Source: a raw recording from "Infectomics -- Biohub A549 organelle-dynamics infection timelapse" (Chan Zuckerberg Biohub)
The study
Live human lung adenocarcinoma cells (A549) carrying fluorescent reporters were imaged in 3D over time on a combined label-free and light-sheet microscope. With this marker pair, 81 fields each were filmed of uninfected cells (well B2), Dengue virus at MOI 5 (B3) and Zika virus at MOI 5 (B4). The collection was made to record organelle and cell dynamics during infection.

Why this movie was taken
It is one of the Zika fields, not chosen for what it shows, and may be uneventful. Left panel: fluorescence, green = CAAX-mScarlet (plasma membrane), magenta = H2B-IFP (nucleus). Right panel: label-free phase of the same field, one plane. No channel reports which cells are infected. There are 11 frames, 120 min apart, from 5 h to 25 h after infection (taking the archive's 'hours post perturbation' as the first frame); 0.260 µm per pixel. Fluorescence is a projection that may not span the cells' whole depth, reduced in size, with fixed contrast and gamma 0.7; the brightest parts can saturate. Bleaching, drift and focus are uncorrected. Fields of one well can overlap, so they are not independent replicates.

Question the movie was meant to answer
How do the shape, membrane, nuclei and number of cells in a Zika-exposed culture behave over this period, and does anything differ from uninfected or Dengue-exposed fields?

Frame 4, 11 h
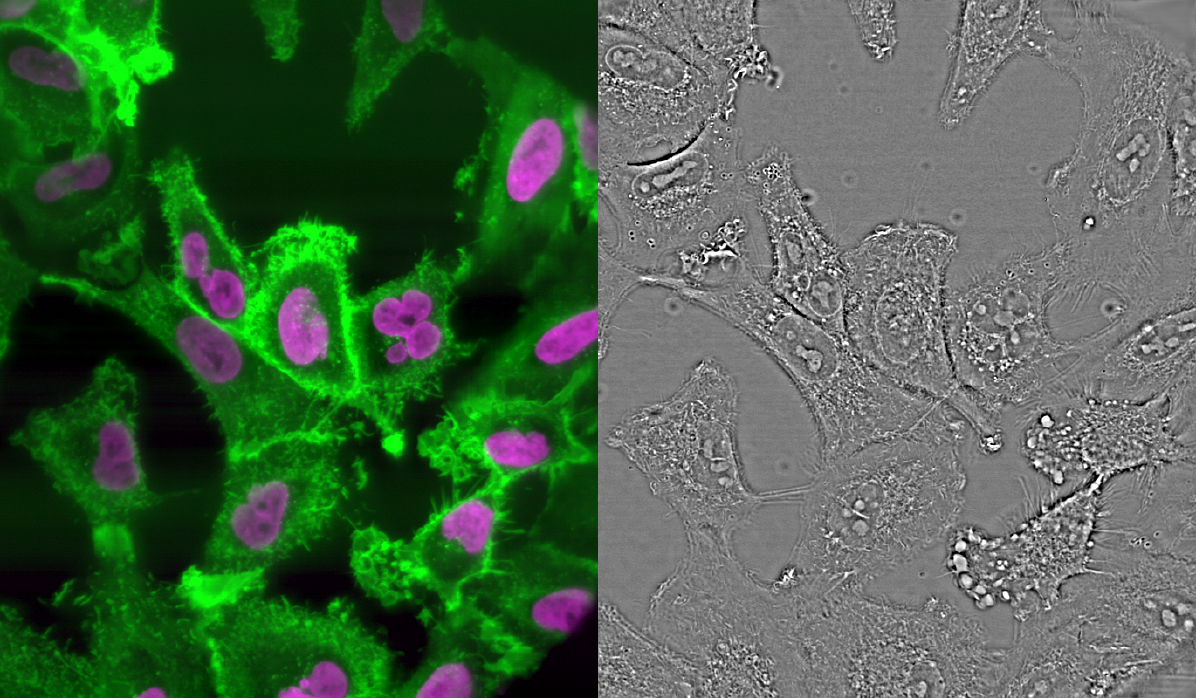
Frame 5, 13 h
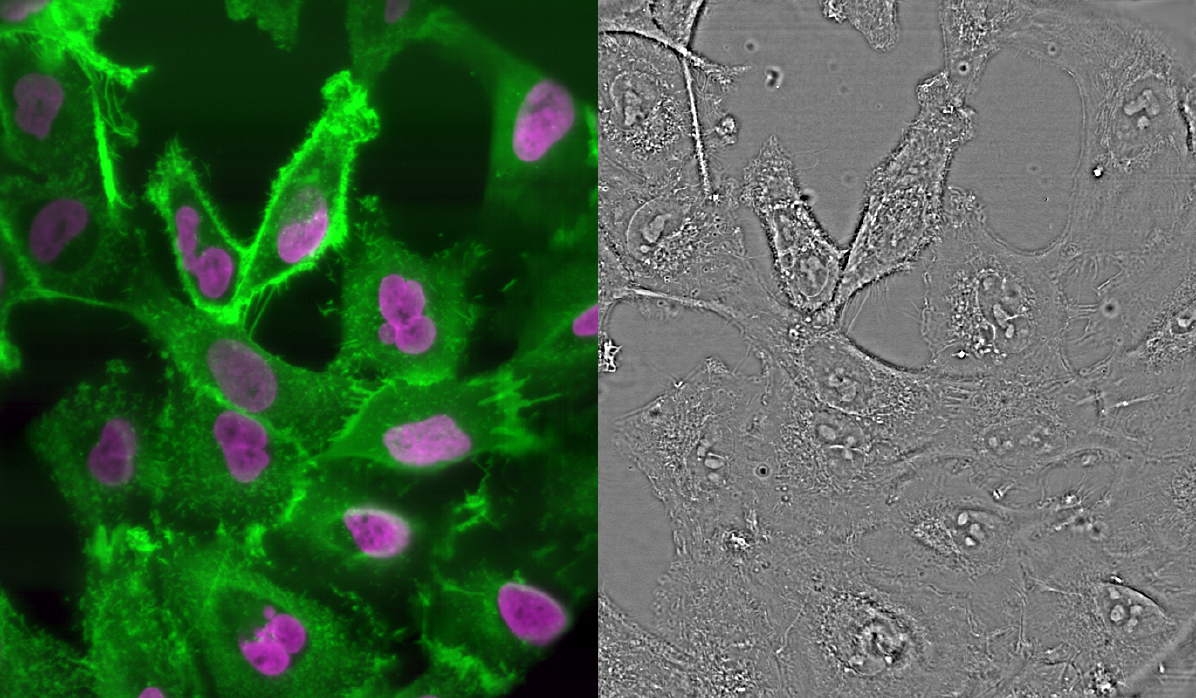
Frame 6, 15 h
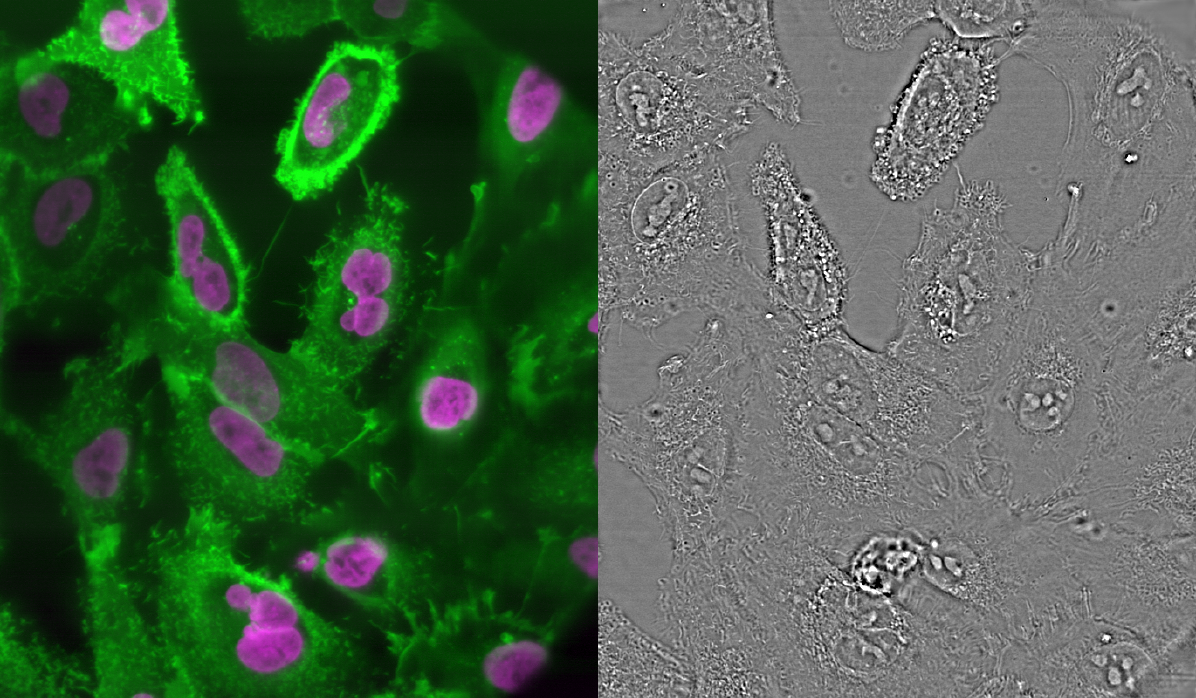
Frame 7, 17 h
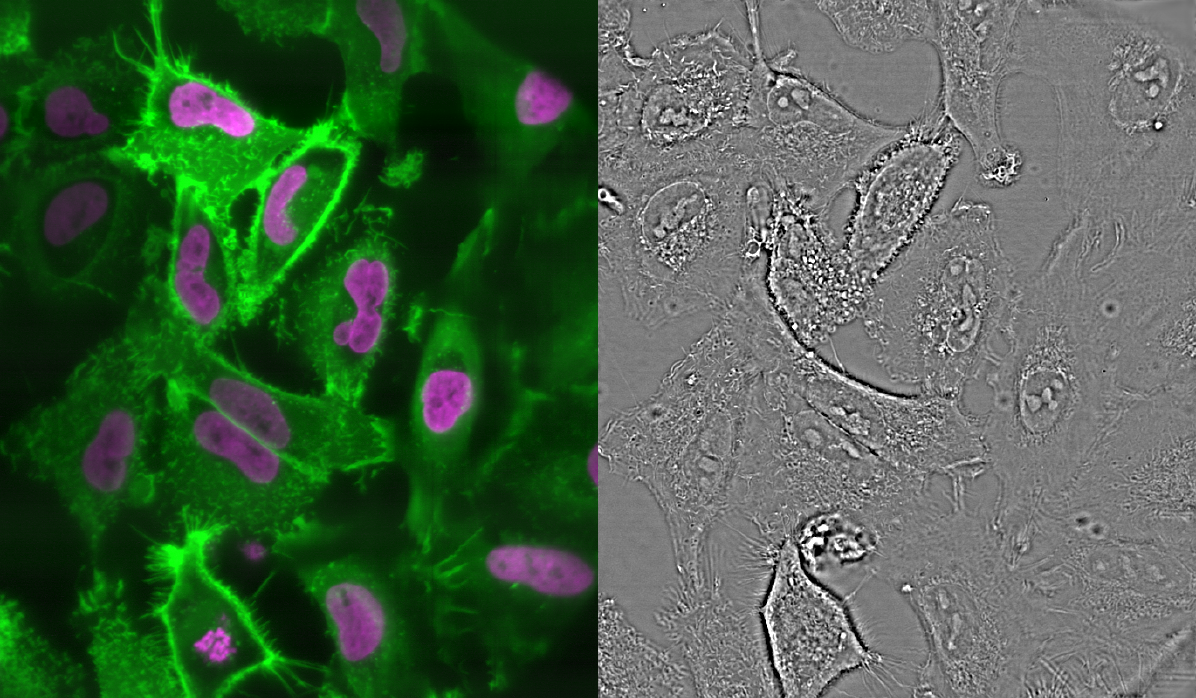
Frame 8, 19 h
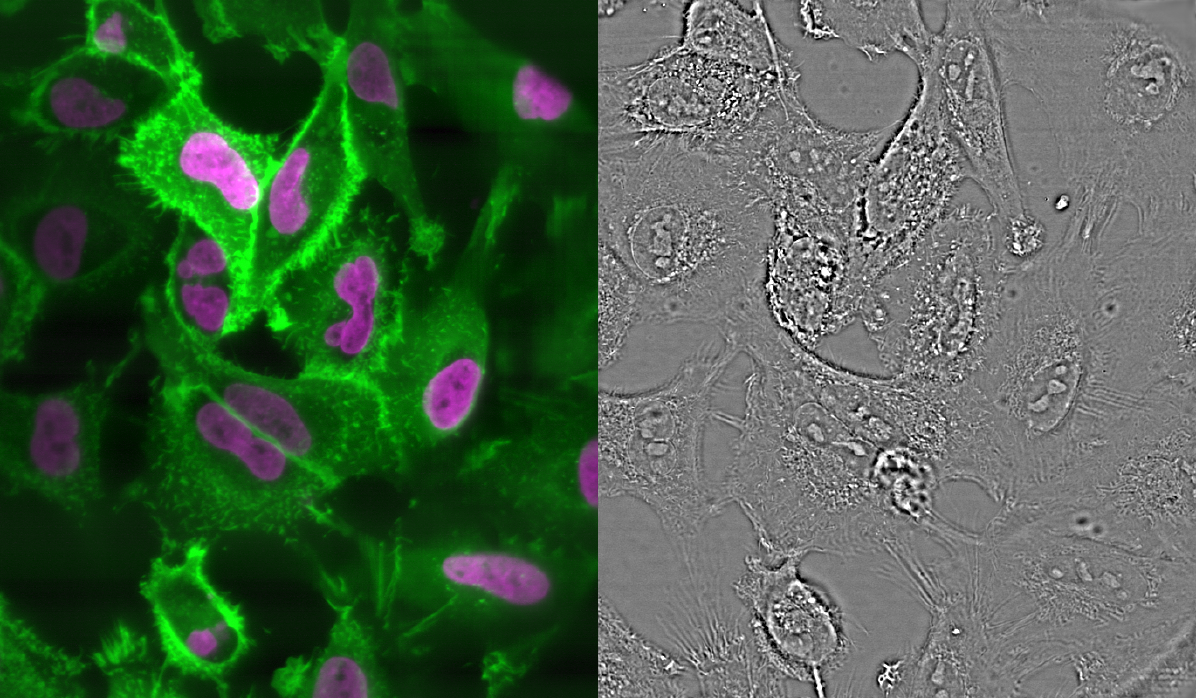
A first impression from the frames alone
CAAX puncta collect over the nucleus hours before the nucleus bends and the cell dies. Frames: fine CAAX-bright specks overlie one side of this nucleus at 11 and 13 h and persist at 15 h, when it is kidney-shaped. At 17 h the nucleus curves around a puncta-containing pocket, and the cell is dead at 21 h. The puncta thus precede the visible indentation, which the notes date to 15 h. Knowledge: CAAX-anchored probes also label endosomal and Golgi-related membranes; Zika remodels ER beside the nucleus. Inference: growth of a juxtanuclear endomembrane mass could press the nucleus, but surface folds projected over it could look alike.

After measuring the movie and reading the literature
Membrane specks near a bent nucleus look ordinary
In one cell of a Zika-exposed culture, membrane-marker specks lie beside a nucleus that bends before the cell is probably lost, but the nucleus already looks uneven when the specks are first noted, and one uninfected cell had similar specks in a notched nucleus that later rounded up while the cell lived on.

What could not be tested comes first. Without the z-stack the puncta cannot be placed in depth, and without infection or organelle markers their nature is unknown. Whether they gather on one side of the nucleus is also unresolved: the asymmetry is not significant (three frames combined p=0.13), but with 14-21 puncta the test would find a 75:25 split only 16-20% of the time.

What is seen in this one cell: real round CAAX puncta, not bleed-through from the nuclear channel. By eye they favour one side of the nucleus at 11 and 13 h, and point densities agree (1.5-3 fold at 11-15 h), with no p below 0.05. They precede the clear outline bend at 15-17 h. They do not demonstrably precede all nuclear change: puncta are scattered in the cell at 9 h, and at 11 h H2B already has a dim shoulder on which spots preferentially lie (p=0.001-0.023). At 13 h the dim side has 0.28 of bright-side H2B. Solidity falls from 0.93 to 0.78 at 17 h and returns to 0.89 at 19 h, so the bend was easing before the cell was probably lost. Three neighbours with different nuclear shapes are replaced by three blebbed bodies at 21 h.

The projection could have produced much of this. A tilted nucleus sharing the line of sight with puncta-bearing cytoplasm looks like puncta over a dim nuclear side. The matched cell's nuclear area reads 57 um2 at 9 h and 249 um2 at 11 h, which suggests that parts of thick cells are missed.

The main comparison is 1 cell in 1 of 3 uninfected movies. It has CAAX puncta in and around a deeply notched nucleus at 5-9 h, an oval nucleus by 13 h, and is alive at 25 h. Its puncta also favour low H2B. It shows that the association occurs without virus and need not end in death; it does not show which came first.

Some measurements favour the reader. Concave nuclei with at least two pocket puncta are 16 of 29 in the main field and 7 of 44 in uninfected fields, and pocket density is about twice as high in Zika. These recount a few cells of one field; the other Zika field gives 1 of 6.

I put ordinary juxtanuclear endomembrane beside a curved nucleus, in projection, at about 70%. The nearest paper opened shows Zika vesicles on one side of the nucleus in A549. Only the order in one cell is left as new, with cause untested. The archive record says nothing about it.

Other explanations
1) A growing endomembrane or Zika replication-compartment mass presses on the nucleus: about 15%. For: puncta are seen before the clear bend; main-field puncta counts are high; asymmetric Zika compartments in A549 by 24 h are published; granular phase texture in the concavity at 15-17 h. Against: no proven build-up, H2B uneven from the first frame cited, outline relaxing by 19 h, similar picture in 1 uninfected cell. Pressure itself cannot be tested here.
2) Dorsal surface folds or microridges account for most of the puncta: about 12%. For: projection; ridges cross nuclei in other cells. Against: round spots well inside the cortex. Needs the z-stack.
3) Bleed-through or noise: under 3%; no red counterpart outside the nucleus.
4) Nuclear bend as an early step of death: untestable with 1 cell. Two neighbours with other nuclear shapes seem lost in the same interval, and bent or lobed nuclei persist in living cells.

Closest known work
Nearest: PMC13288479 (opened, passages only): Zika and West Nile replication vesicles cluster on one side of the nucleus at the MTOC in A549, in about 80% of Zika-infected cells by 24 h. Same cells and juxtanuclear asymmetry; differs in fixed viral/ER stains, not CAAX; no nuclear bending in the passages read. Left as possibly new: only the order CAAX puncta, bend, death in 1 cell, whose cause and generality are untested.
PMC13517270 (opened, passages only): toroidal Zika compartment beside the nucleus, from ER, recruiting Golgi, centrosome in its core; other cells; no match for indent, kidney or deform.
PMC7708840 (opened, passages only): crescent-shaped perinuclear ER in Zika infection; no nuclear bending in the passages read.
PMC3447744 (opened, passages only): cytomegalovirus kidney-shaped nucleus around a juxtanuclear secretory/endosomal compartment, dynein dependent; closest picture, different virus.
PMC7893820 (opened, passages only): RAS CAAX proteins on Golgi and ER; cites recycling-endosome transit; explains CAAX endomembrane signal in general.
PMC10766649 (opened, passages only): SUN2 in flavivirus replication; nothing on nuclear bending for the terms searched.

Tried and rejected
First segmentation merged the nucleus with cortex or a neighbour in frames 1 and 8, so those rows are unused. Automatic interior masks failed in frame 5 and were replaced by hand-drawn regions. The population pocket score mixes lobed and touching nuclei and recounts the same cells over time; counts are given without p values. The population asymmetry test gave few positives everywhere (3/20 and 2/36 Zika, 8/75 uninfected, 1/32 Dengue), but the synthetic control shows the test has low power for such counts (0.09-0.45 for a 75:25 split), so its negatives are not used as evidence. Bleed-through tested and rejected. Focal-cell identity from 5 to 11 h and from 19 to 21 h is by position only. No systematic tracking of bends and deaths across movies was done.

